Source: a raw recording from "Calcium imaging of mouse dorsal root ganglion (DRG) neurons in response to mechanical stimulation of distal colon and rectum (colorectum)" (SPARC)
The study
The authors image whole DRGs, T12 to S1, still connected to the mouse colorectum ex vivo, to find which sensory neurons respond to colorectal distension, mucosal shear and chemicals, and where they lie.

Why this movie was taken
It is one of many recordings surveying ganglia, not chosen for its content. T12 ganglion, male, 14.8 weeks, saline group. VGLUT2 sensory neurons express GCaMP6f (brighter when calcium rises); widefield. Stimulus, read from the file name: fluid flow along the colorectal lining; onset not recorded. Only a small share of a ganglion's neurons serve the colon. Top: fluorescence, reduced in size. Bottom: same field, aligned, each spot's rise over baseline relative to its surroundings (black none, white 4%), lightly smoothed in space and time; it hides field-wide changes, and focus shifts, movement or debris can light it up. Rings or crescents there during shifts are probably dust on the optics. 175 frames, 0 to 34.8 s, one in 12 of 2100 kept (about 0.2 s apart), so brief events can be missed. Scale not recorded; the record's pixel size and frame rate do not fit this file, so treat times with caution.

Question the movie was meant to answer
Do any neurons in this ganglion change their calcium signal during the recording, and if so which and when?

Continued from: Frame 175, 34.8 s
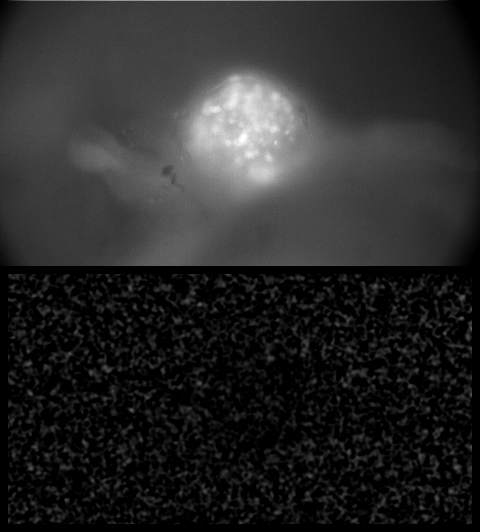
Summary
This T12 ganglion houses sensory neurons whose peripheral axons reach skin, muscle and viscera. Tracing in mice finds some colonic neurons at T12, mostly serving proximal colon and only a few the distal colon [PMC11263295]. Flow along the colonic lining should open mechanically gated channels in endings there. Spikes reaching the soma would open calcium channels and brighten GCaMP6f. In other DRG work one spike usually adds more than 3%, cleared within 1 to 2 s [PMC6513768].

The well-focused VGLUT2 neurons showed no such transient from 0 to 34.8 s. They kept their relative brightness while nearly all dimmed by about 2% together, as bleaching would do. A faint haze over the deep lower cluster declined steadily, as it also does in another flow recording of this ganglion, so it is probably bleaching or drift. The nerve or root on the side away from the debris jerked at 23.2 s and returned. The ganglion briefly dimmed and blurred as a whole at about 26.0 s, and more weakly at 33.2 s, as a focus change or tilt would produce. Weak rises of under or about 1% on the debris-side flank, and one beside a soma at 16.0 s, are the only tentative candidates.

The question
The movie answers this partly. I saw no neuron with a convincing calcium change; the frames at 0.0, 6.4, 17.6, 23.6 and 34.8 s illustrate the steady somata. The doubtful candidates are a flank site at about 13.8 to 16.6 s, a mark beside a focused soma at 16.0 to 17 s, and two further flank sites, one clearest at about 32.0 to 32.6 s and one rising from about 31.4 s and still present at the end. None exceeds the chance dips found elsewhere in the ganglion.

Another flow recording of this ganglion shows what a response looks like: at least three cell-sized spots rise by 1.5 to 3% over up to about 2 s and stay raised for seconds. Here those three spots show no comparable rise. Deep neurons, cells firing only a spike or two, and events between kept frames could be missed. Because flow onset is unknown, the silence does not show that these neurons are insensitive to flow.

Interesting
1. The same ganglion holds neurons that were active in another flow recording but gave no comparable response here. Flow may have started late or been weaker, endings may adapt or vary between trials, or the other activity may not have been driven by flow. The difference is clear, its cause unknown. Repeated trials with flow logged against the frames would separate these.

2. Weak rises appeared at three different places on the debris-side flank, at least two soma widths apart, so they are not one neuron firing repeatedly. The lower one lies about one soma width from the centre of a broad, probably deep spot that responds in the other recording. Sparse firing in deep neurons, noise or drift could each explain them. Confidence is low. Confocal or two-photon imaging of that depth, at full frame rate, with repeated flow trials, would test it.

3. The nerve or root jerked by about half a soma's width nearly 3 s before the somata dimmed together. The whole preparation was left slightly displaced from 23.4 s until about 28.4 s. Colonic contraction or flow onset might tug the attached tissue. I am confident of movement, but not of its cause or of a link to the dimming. Filming the colon and logging flow, with and without a smooth-muscle relaxant such as nifedipine applied only to the colon, would separate these.

